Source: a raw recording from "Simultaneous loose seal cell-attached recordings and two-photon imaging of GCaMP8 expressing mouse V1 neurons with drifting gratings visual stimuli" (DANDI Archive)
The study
The authors test how quickly and sensitively green calcium sensors (jGCaMP8s/m/f, jGCaMP7f, XCaMP-Gf) report action potentials in mouse primary visual cortex, by two-photon imaging while one neuron is recorded with a loose-seal pipette.

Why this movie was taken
It is one of many such recordings, not chosen for what it shows. Layer 2/3 of a lightly anaesthetised male mouse (479571), logged depth 111 µm; AAV-delivered jGCaMP8s brightens as calcium rises in cell bodies and neuropil. The recorded pyramidal neuron lies about 24% from the left and 67% from the top of each panel. Top: fluorescence, fixed contrast, gamma 0.7. Bottom: same field, dF/F against each pixel's 25th percentile in the clip, extra smoothing, black -25.7% to white +192.6%. Full-field drifting gratings (0.05 cycles/degree, 1 Hz) last 2 s, starting every 4 s from 1.7 s; directions in order: 180, 135, 0, 135, 90, 270, 180, 90, 225, 225, 270, 45, 270, 45, 180°. The clip is a 59.52 s excerpt; 30 raw frames (122 Hz) are averaged per frame, about 0.25 s, so fast kinetics are blurred. Motion-corrected by the authors; no bleaching correction. Pixel 0.39 µm; the view may be rotated or mirrored.

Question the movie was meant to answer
Does fluorescence change in the recorded neuron, other cells or neuropil, when, and how does it relate to the gratings and recorded spikes?

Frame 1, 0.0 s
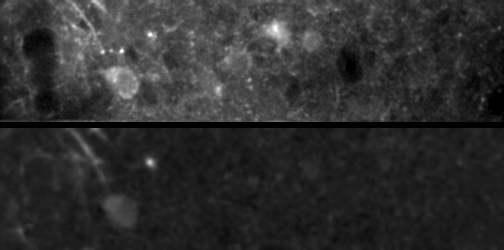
This is superficial layer 2/3 of mouse visual cortex, where pyramidal neurons integrate synaptic input on their dendrites and fire when a visual feature suits them, often an edge of a particular orientation or drift direction. Each action potential opens voltage-gated calcium channels; calcium binds the calmodulin part of jGCaMP8s, which brightens, then dims as pumps and exchangers clear the ion. Neuropil signal pools many axons and dendrites, whereas the loose-seal pipette reports spikes from one cell. Drifting gratings will test whether that cell and its neighbours are driven, and by which directions.

No grating is on yet, but the recorded neuron is already above its own baseline: its soma stands out evenly in dF/F, by about 30%. The pipette logs no spike as the clip opens, so this is probably calcium left from firing just before it. Thin parallel neurites running toward the soma are raised too, as is an isolated punctum nearby, perhaps a bouton or a cross-cut neurite; the neurites could be passing fibres of another cell as easily as its dendrites. Other somata and the neuropil, including the close-up region, sit near baseline, so activity is local rather than a network-wide event. The dark gaps are probably vessels and sensor-free cells.

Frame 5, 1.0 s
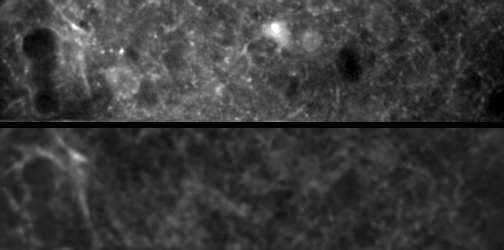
The local circuit passes through a brief spontaneous episode while the recorded neuron's leftover calcium clears. No grating starts until 1.7 s, so vision cannot be the trigger. The neuron's soma dims from about 30% to 23% dF/F by 0.2 s, then stops standing out because the neuropil around it rises to the same level by 0.5 s; it is near 15% by 0.7 s. The pipette logs no spikes here, so the decline fits pumps and exchangers clearing calcium, with jGCaMP8s unbinding adding its own lag.

At about 0.5 s the neuropil rises by some 20% across the field, and a soma far from the recorded cell brightens as a nucleus-sparing ring, peaks near 0.7 s and fades by 1.0 s. This is probably shared synaptic drive, such as an up-state common under light anaesthesia, recruiting few somata here. Neurites beside the vessel dip, then brighten again by 1.0 s, so they probably follow their own parent cells, although a small shift in depth cannot be excluded.

The parallel neurites beside the recorded neuron stay bright while its soma dims, which suggests they belong to another cell.

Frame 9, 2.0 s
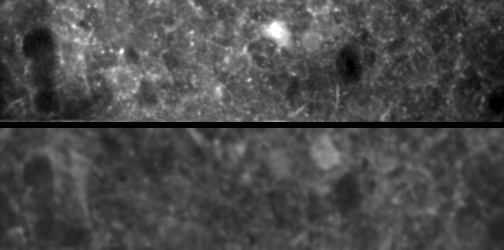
The first grating (180°) comes on at about 1.7 s, yet no clear visual response has built up by 2.0 s. The recorded neuron's soma stays at about 20% dF/F, below the neuropil around it, and the pipette logs no spikes in roughly the first 0.3 s, so the cell is silent rather than firing too sparsely to see.

The neuropil rises gently, mostly away from the recorded neuron, and a soma-sized patch beside the brightest cell gains signal. Both begin by 1.2 to 1.5 s, before the grating, so vision did not start them, although it could add to them later. The patch first looks hollow, then fills evenly by 2.0 s, when it reaches about 90%.

Spontaneous firing could raise its calcium, but tissue movement in depth is a strong alternative: vessel outlines change, a dark gap opens beside one vessel, and some neurites fade while others sharpen. The fading perivascular neurites may likewise be leaving the plane rather than clearing calcium.

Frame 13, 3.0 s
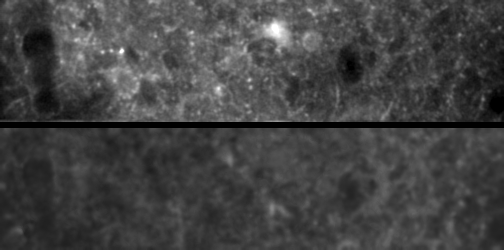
The 180° grating has now been on for about 1.3 s without driving the recorded neuron. Its soma stays below the surrounding neuropil in dF/F, with a dim nucleus and brighter cytoplasmic ring, and the pipette logs no spikes, so averaging is not hiding a response; this direction may simply not suit the cell.

The patch beside the brightest cell loses most of its excess signal between 2.0 and 2.5 s. The perivascular neurites fade over the same period. Calcium clearance after a short burst could be fairly quick, but distant structures fading together favours tissue settling back in depth, so it is unclear whether the patch marked a firing neuron.

Neuropil beyond the dark vessel brightens weakly at 2.5 to 2.7 s, then falls by 3.0 s while the grating continues. Visually driven axons and dendrites could produce this, perhaps following one grating cycle, but one small rise cannot separate that from spontaneous activity or residual movement. A short branched process appears only at 3.0 s.

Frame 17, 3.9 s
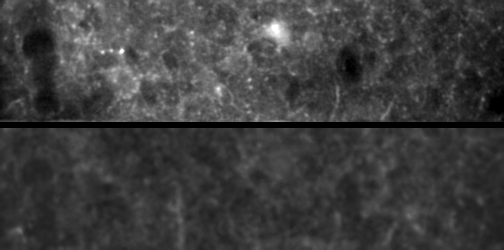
The local network shows its most grating-consistent change so far, while the recorded neuron still does not join in. From 3.2 to 3.7 s, as the first 180° grating finishes, the neuropil brightens weakly again, most clearly beyond the dark vessel, then dims by almost half across much of the field by 3.9 s. Visually driven axons and dendrites losing their input could explain this, since jGCaMP8s can decay within a few hundred milliseconds.

A long, thin neurite arching past the recorded soma brightens by 3.4 s, stays bright at 3.7 s and is almost gone by 3.9 s. That suggests a calcium transient in one axon or dendrite. The soma itself stays dimmer in dF/F than the neuropil around it and the pipette logs no spikes, so the neurite probably belongs to another cell.

Depth movement remains a competing explanation: at 3.9 s one pale soma blurs while other neurites sharpen or newly appear, so the end-of-grating drop may not be purely calcium. The branched process seen at 3.0 s vanished by 3.2 s.

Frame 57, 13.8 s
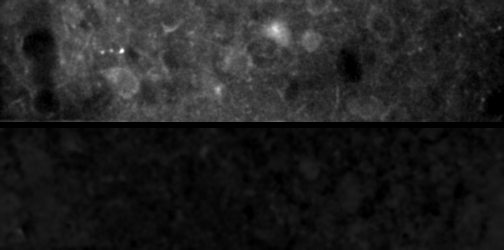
The pyramidal neuron beside the dark, sensor-poor cell gives the clearest somatic response so far, to the first 135° grating (5.7 to 7.7 s). Within about 0.4 s of onset, at 6.1 s, its soma jumps from below baseline to over 80% dF/F together with its apical dendrite and a thin basal process, so a burst with calcium entry into the dendrites is likely; it clears over about a second while the grating continues. Neuropil barely responds to this grating, so the cell's rise is not contamination.

The wider network swings between activity and lulls. Neuropil sits 15 to 20% below baseline just before this grating and again at 8.6 s. Under the 0° grating (9.7 to 11.7 s) it brightens by 10.3 s, dips slightly at 10.8 s and reaches a broader peak at 11.8 s, then falls sharply by 12.8 s and is about 15% below baseline by 13.5 s, probably a down-state with input and firing withdrawn. A soma near the large vessel peaks at 11.8 to 12.0 s, around grating offset, then fades by 13.3 s. The steady bright puncta argue against lost illumination.

The recorded neuron shows no transient and the pipette logs no spikes. The second 135° grating has run only about 0.1 s, too briefly to judge.

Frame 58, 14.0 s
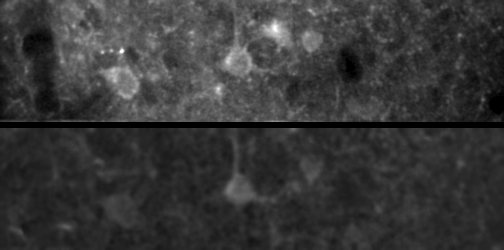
The network leaves its lull about 0.3 s into the 135° grating. Neuropil calcium returns from below baseline to slightly above it across the field. The pyramidal-shaped neuron beside the dark, sensor-poor cell switches from barely visible to the strongest responder: its soma rises to over 50% dF/F, together with a thick dendrite leaving its apex and a thinner process at its base. That shared rise suggests a short burst, with back-propagating spikes opening calcium channels in the dendrites.

The timing suits a visual onset response, since spikes reach mouse V1 within roughly 0.1 s and jGCaMP8s rises quickly. The same cell responded with a similar delay to the first 135° grating, which favours a real stimulus preference over a chance up-state, although two trials cannot define its tuning.

The recorded neuron also joins in. The pipette logs two spikes at about 13.9 s, and its soma rises to about 24%, with about 31% at the base of its tapered process, above the roughly 10 to 15% of the neuropil around it. Steady puncta support real calcium rises; a branched neurite and several cell outlines fade, so depth movement may contribute.

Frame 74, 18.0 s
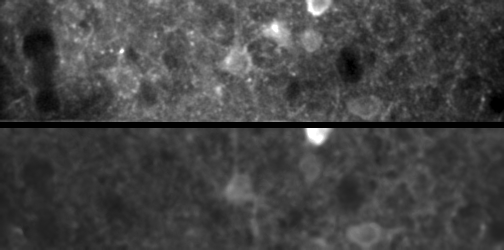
The network completes another swing from activity into a lull and back. The pyramidal neuron's transient peaks at about 120% dF/F at 14.3 s, is still near 60% at 14.8 s and mostly gone by 15.2 s, before the 135° grating ends at 15.7 s, as expected if firing stops or adapts and calcium is cleared. Neuropil then sinks below baseline by 16.7 s, probably another down-state.

One soma at the field edge breaks this silence first. Its cytoplasmic ring is brighter by 17.2 s, about half a second before the 90° grating, so its activity began spontaneously. By 18.0 s it exceeds the dF/F ceiling, probably through burst firing that the grating may have reinforced; movement into view seems less likely to explain so large a rise.

At 18.0 s neuropil recovers, and the same pyramidal neuron and its dendrite brighten again, as does a ring-shaped soma also raised at 14.8 s. The pyramidal neuron exceeds the neuropil by only about 45% here, against about 80 to 100% on the two 135° trials, so it responds to more than one direction but seems to prefer 135°. The recorded neuron fires one logged spike at 14.3 s; its soma holds at 20 to 28% until 14.5 s, barely above neuropil, then clears, and it adds nothing at 18.0 s.

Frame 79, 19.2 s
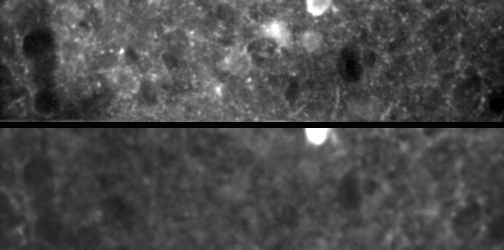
While the 90° grating continues, the brief somatic response gives way to broader, weaker neuropil activity. The pyramidal neuron's excess over neuropil shrinks by 18.2 s and it merges with its surroundings by 18.4 s, so its calcium transient was probably short. The ring-shaped soma peaks at about 18.4 s at over 100% dF/F, holds at 18.7 s, then drops sharply by 18.9 s and is lost in the neuropil by 19.2 s. So quick a loss fits firing that stops and fast clearance, though a depth shift may help.

Neuropil rises until about 18.4 to 18.9 s and eases by 19.2 s, still within the grating. Shared visual or up-state input that adapts could explain this.

The edge soma stays near or above the dF/F ceiling, probably through continued firing that replenishes calcium. Its small dip at 18.4 s, while an adjacent process brightens, could be a pause in firing or slight tissue movement.

The recorded neuron again shows no transient above the neuropil, and no spikes are logged. A thin upright process below the pyramidal neuron outlasts its soma, so it probably belongs to another cell.

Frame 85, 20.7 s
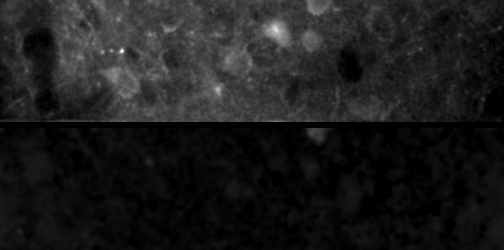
The network drops into another down-state as the edge soma stops replenishing its calcium. Neuropil falls most steeply between 19.2 and 19.4 s, before the 90° grating ends at 19.7 s, then sinks below baseline by 20.4 to 20.7 s. Stimulus offset therefore cannot have started the fall; adaptation or withdrawal of shared synaptic drive probably did. The bright puncta near the recorded neuron hold their brightness, which favours falling neuropil calcium over lost illumination.

The edge soma drops below the dF/F ceiling by 19.7 s and decays over about a second, staying above baseline at 20.7 s. Pumps are probably clearing a large burst-driven calcium load.

Within the lull, thin parallel neurites near the large vessel and a separate punctum brighten at 20.2 to 20.4 s, then mostly fade. The same pair was raised at 0.0 s, so they may be parts of one spontaneously active axon or dendrite. The recorded neuron emerges from the dimming haze without any dF/F transient, and no spikes are logged.

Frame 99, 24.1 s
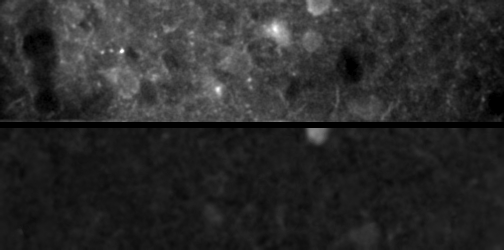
The network leaves its down-state as the 270° grating starts (21.7 s) and gives a strong shared response, though a weaker one than under 90°. Neuropil is about 20% below baseline until 21.6 s, nears baseline by 21.9 s and peaks at about 22.6 s; it eases through 23.6 s and is slightly below baseline by 24.1 s, so pooled axonal and dendritic input probably adapts before withdrawing.

The edge soma has cleared its earlier calcium by 21.4 s, reloads by 21.9 s and exceeds the dF/F ceiling by 22.1 s, probably through renewed bursting. Strong signal during both 90° and 270° would fit orientation tuning, but its earlier rise preceded the grating. The ring-shaped soma near the opposite edge peaks at 22.4 s, merges with neuropil by 22.9 s and rises again at 23.4 s. A further soma, with a thin process, brightens only late: it climbs from 23.1 s to nearly 100% at 23.4 s, about 1.7 s after onset, and is gone by 24.1 s. Such staggered timing suggests that cells respond at different phases of the drifting grating.

The recorded neuron fires one logged spike, at 23.1 s. Its soma gains only a few percent then, too little to stand out from neuropil.

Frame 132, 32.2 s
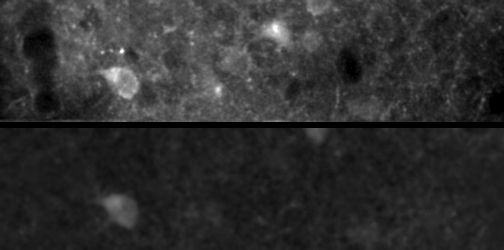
The recorded neuron finally shows a clear calcium transient, built from two short bursts straddling the end of the second 90° grating. The pipette logs four spikes at about 31.4 s, with the grating still on, and the soma jumps from baseline to about 63% dF/F at 31.5 s, with about 80% at the base of its tapered process, probably a dendrite. It sags to 37% at 31.7 s; three more spikes at 32.0 s, after offset, bring it back to nearly 50%, still present at 32.2 s. Neuropil is by then near baseline, so contamination cannot explain this. The first burst came 1.7 s into the grating, so a late visual response is possible, as is spontaneous firing. A lone spike at 26.3 s, during 180°, leaves no trace above the neuropil.

Before this, neuropil sinks about 20% below baseline by 25.6 s and recovers under the 180° grating. Under 90° it peaks at 30.7 s and falls by 31.0 s with the grating still on, suggesting adaptation again. The edge soma is silent until 29.8 s, loads by 30.0 s, nears the ceiling at 30.7 s and then clears. Repeating its 90° response without an earlier rise strengthens the case for visual drive. A perivascular neurite and another soma are active by 29.3 s, before the grating, so spontaneous activity continues.

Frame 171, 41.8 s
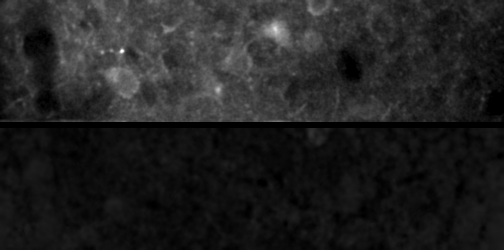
The recorded neuron fires a strong burst in the gap between the two 225° gratings. The pipette logs seven spikes at 36.9 to 37.1 s, about 0.6 s before the second grating (37.7 to 39.7 s), and its soma rises from neuropil level to about 80% dF/F by 37.1 s, with over 110% at the base of its tapered process and thin dendrites lit around it. It falls to about 30% by 37.9 s and merges with neuropil by 38.6 s. Vision cannot have triggered this unless the previous grating did so more than a second after ending; spontaneous firing is simpler. A single spike at 41.1 s adds only a small rise.

The network responds to both 225° gratings. Under the first, neuropil rises from a lull to about 35% by 34.4 s and stays up to the end, and the ring-shaped edge soma reaches about 80% at 34.4 s. Under the second, neuropil peaks at 38.6 s, sags at 39.1 s and peaks again at 39.8 s, just after offset, which simple adaptation cannot explain; grating cycles or successive up-states may drive it. The edge soma joins only the first wave.

Neuropil collapses by 40.3 s and stays below baseline from 40.6 s. At 41.8 s, just after the 270° grating starts, the soma that responded to earlier 90° and 270° gratings reappears as a crisp ring, gaining nearly 30% while neuropil gains only a few percent, probably its first spikes.

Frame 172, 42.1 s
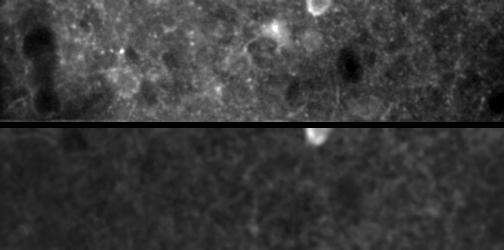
The network leaves its down-state about 0.4 s into the second 270° grating, and the edge soma takes on a large calcium load. Neuropil recovers from below baseline to slightly above it across the field, while the bright puncta near the recorded neuron barely change, favouring renewed axonal and dendritic calcium over changed illumination. Visual drive fits this timing, as does an up-state triggered by the grating.

The edge soma rises from about baseline to near the dF/F ceiling within one averaging step, brightest in its cytoplasm around a dimmer nucleus, probably through a burst of spikes that continues the small rise seen at 41.8 s. Its outline stays in place, so depth movement alone cannot explain the gain. It has now loaded at each of the 90° and 270° gratings shown so far, which strengthens the case for visual drive.

The recorded neuron shows no transient and no spikes are logged. Its smooth soma turns granular and merges with neuropil, probably as neurites around it brighten.

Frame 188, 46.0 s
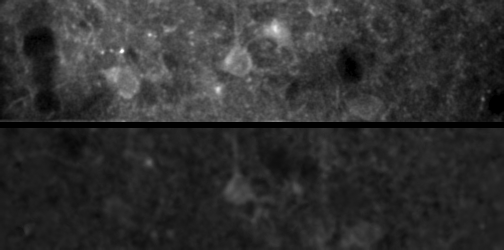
The network runs one full cycle: a strong response to the 270° grating, a deep lull, then fresh recruitment as the 45° grating begins. Neuropil calcium climbs through 42.8 s and peaks at 43.3 to 43.5 s, then falls to near baseline by 44.0 s, just after offset, and well below it by 45.3 s, while the bright puncta stay steady, so axons and dendrites are really losing calcium.

The edge soma reaches the dF/F ceiling by 43.0 s and clears over about two seconds, probably by pumping out a burst-sized load. Other somata take turns: the ring-shaped one peaks at 42.3 s, a second at 42.5 s, and the one with a thin process only late, at over 120% at 43.5 s, fading by 44.5 s. This last cell also joined about 1.7 s into the first 270° grating, so its delay is repeatable and probably set by the moving stripes.

The recorded neuron fires three logged spikes at 45.3 s, deep in the lull and before the 45° grating. Its soma rises to about 25% at 45.5 s, and the base of its tapered process to 45%, while neuropil is about 15% below baseline, then it drops quickly. This is spontaneous firing.

At 46.0 s the pyramidal neuron beside the sensor-poor cell brightens again with its apical dendrite, 0.3 s after onset, but by only about a third of its 135° responses, which fits broad tuning around 135° better than indiscriminate onset drive.

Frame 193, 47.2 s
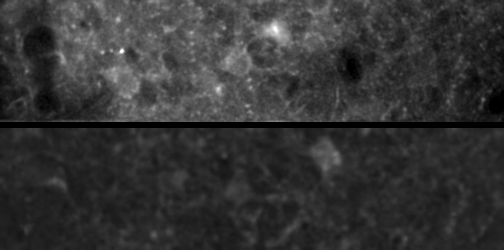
The 45° response passes from a brief somatic signal to shared neuropil activity, then to a few separate cells and neurites. The pyramidal neuron's soma and apical dendrite lose about half of their excess dF/F by 46.2 s and merge with the neuropil by 46.5 s. Calcium clearance after a short burst fits, though a depth shift may help the dendrite vanish so fast.

Neuropil calcium rises across the field to about 46.7 s, then eases by 47.2 s with the grating still on, consistent with adapting or fluctuating synaptic drive. The brightest cell stays darker in dF/F than its surroundings through this peak, which argues against a global illumination change.

As neuropil falls, a perivascular neurite brightens from 47.0 s and a soma near the brightest cell appears abruptly at 47.2 s, with a tapered end. It lies where the patch of 2.0 s was, so a burst in a real cell there is plausible, but movement into the plane is not excluded, as the pyramidal soma faintly re-emerges then. The recorded neuron shows no transient, and no spikes are logged.

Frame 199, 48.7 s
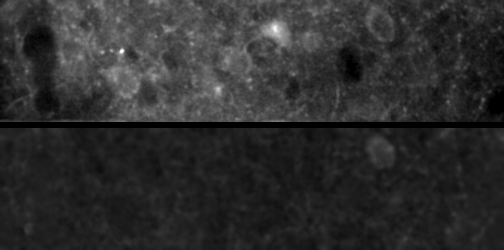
The 45° response ends in two steps: a dip, a weak rebound, then a short quiet spell broken by a single cell. Neuropil calcium falls to about baseline by 47.5 s, slightly before grating offset at 47.7 s, so offset did not start this decline. It recovers weakly at 47.7 to 48.0 s, when a thin oblique neurite also brightens, then falls below baseline by 48.5 s, probably as shared synaptic drive is withdrawn.

The soma near the brightest cell loses most of its dF/F by 47.5 s and is gone by 47.7 s, as the perivascular neurite also fades. Rapid clearance after a short burst is possible, but so brief a signal leaves depth movement likely.

About 1 s after offset, a soma near the field edge appears within one averaging step as a bright cytoplasmic ring around a dimmer nucleus, with a modest dF/F rise. Spontaneous spikes could explain it, as could movement into plane. The recorded neuron shows no transient throughout.

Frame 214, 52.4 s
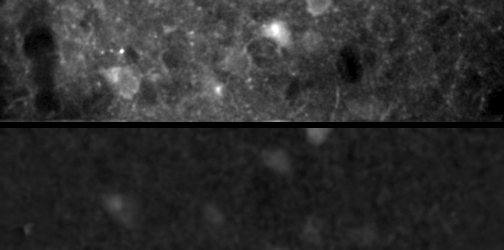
The recorded neuron fires a burst just before the third 270° grating (49.7 to 51.7 s) and another just after it. The pipette logs five spikes at 49.4 s, and its soma jumps to about 54% dF/F at 49.4 to 49.7 s, with about 80% at the base of its tapered process; it decays through 50.2 s and merges with neuropil by 50.7 s, with no further spikes during the grating. Three spikes at 51.9 s, 0.2 s after offset, raise it again to about 45%, fading by 52.4 s. The first burst cannot be visual; the second could be an offset response or more spontaneous firing.

The grating drives strong shared activity, but the network was already awake: neuropil rises by 49.2 s as the ring-shaped soma vanishes. Under the grating it peaks at 50.4 s, dips near 50.7 s, peaks again at 51.6 s and is back at baseline by 52.4 s. The peaks are about 1.2 s apart, roughly but not exactly one grating cycle.

The edge soma loads by 49.9 s, reaches the dF/F ceiling by 50.2 s and is clearing by 52.4 s, probably after sustained bursting; repeating its earlier 270° responses strengthens the case for visual drive. Two other somata brighten, dim and brighten with the neuropil, while a third, the late responder of the earlier 270° trials, rises near 51.1 to 51.4 s, starting in the dip. Firing at different grating phases probably explains this.

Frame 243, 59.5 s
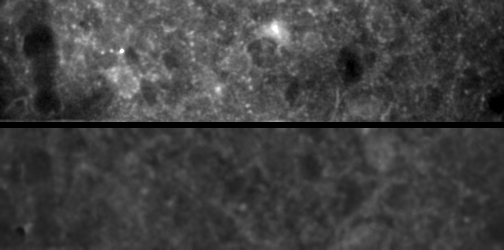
The recorded neuron gives its largest calcium transient of these notes, again between gratings. Two bursts are logged, seven spikes at 56.5 s and six at 57.0 to 57.2 s, after one spike at 55.9 s. Its soma jumps to about 67% dF/F at 56.5 s, 0.8 s after the 45° grating ends, climbs to about 130% at 57.3 s and is still about 60% at 57.8 s, as the 180° grating starts. Cytoplasm, tapered process and thin basal processes brighten together in place, as expected when bursts drive calcium into the dendrites. The signal then falls more slowly, staying near 50% until 58.8 s and about 30% by 59.3 s; one spike is logged at 58.7 s, so 180° drives little firing. With the earlier bursts at 36.9, 45.3 and 49.4 s, also in gaps but at varied delays, spontaneous firing fits better than a fixed offset response.

Neuropil stays raised past the 45° grating, falls to slightly below baseline by 57.8 s, then recovers by 58.5 s under 180°, a brief lull ended by shared input. The pyramidal neuron that prefers 135° rises weakly late in the 45° grating, at 55.3 s. A ring-shaped soma peaks near 100% at 56.5 s, outside any grating, fades, and peaks higher at 58.8 s during 180°, so its firing is not tied to one stimulus.

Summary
In this piece of layer 2/3, pyramidal neurons and neuropil load calcium when they are driven and clear it when firing stops. jGCaMP8s reports both. Neuropil calcium rose and fell in shared waves that followed the gratings: it averaged about 24% dF/F during them against about 3% in the gaps, rising within about 0.5 s of onset and falling within about 0.5 to 0.8 s of offset. Deep lulls below baseline came before many gratings (for example 13.5, 21.6, 25.6, 41.6 and 45.5 s), probably down-states under light anaesthesia. Some recoveries and falls did not match grating edges, so activity was not purely visual.

One edge soma was the strongest responder. It reached or neared the dF/F ceiling during all five 90° and 270° gratings, and cleared over one to two seconds each time. A pyramidal neuron beside the sensor-poor cell brightened with its apical dendrite soon after both 135° gratings (6.1 and 14.3 s, excess over neuropil about 80 and 100%), less under 90° (18.0 s) and 45° (46.0 s). The recorded neuron had clear transients at 31.5 to 32.2, 37.1, 45.5, 49.4 to 49.7, 51.9 and 56.5 to 57.8 s. Slight tissue movement in depth may account for some sudden appearances, mainly in the first two seconds.

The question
Largely answered. Fluorescence changes in the recorded neuron, in other cells and in the neuropil. Neuropil and several somata follow the gratings; the edge soma loads at every 90° and 270° presentation and comparably at no other. The recorded neuron follows its spikes, not the gratings. All eight logged bursts of three or more spikes (31.4, 32.0, 36.9, 45.3, 49.4, 51.9, 56.5 and 57.0 s) raised its soma, by about 20 to 90 percentage points within about half a second, most clearly at the base of its tapered process. The pair at 13.9 s gave a small rise, and single spikes gave little or nothing distinguishable from neuropil, partly because frames are averaged over 0.25 s. About 10 of 47 logged spikes fell during gratings, although gratings filled half the time, and only one of the eight bursts (31.4 s, late in a 90° grating) did. Direction tuning cannot be assigned.

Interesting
First, cells beside each other read the gratings differently. The edge soma responds to one orientation in both drift directions, while a soma with a thin process responded best to 270°, at 1.4 to 1.8 s after onset on all three trials, and the pyramidal neuron preferred 135°. I am fairly confident of the edge soma, although its first rise began about 0.5 s before the grating. In other mouse V1 recordings, isoflurane weakened direction but not orientation selectivity [PMC4338011]. More trials per direction and blank trials would test this.

Second, neuropil was a steadier reporter of the stimulus than most somata, as in other mouse V1 imaging [PMC5519560]. It sometimes collapsed before offset, as at 19.2 to 19.4 s, from adaptation or the end of an up-state. The falls are real, because the brightest punctum kept its contrast; smaller dF/F changes in vessels are weak evidence, since dim pixels are damped. Neuropil calcium tracks local field potential under anaesthesia [PMC9950142], so recording both, with awake controls, could separate these causes.

Third, the recorded neuron fired mostly while neuropil was quiet or falling. Its gap bursts came anywhere from 0.2 to 1.7 s after offset, which fits spontaneous bursting, perhaps with suppression during gratings, better than a fixed offset response. With so few bursts, confidence is low; aligning spikes to many offsets and to blank periods would decide.

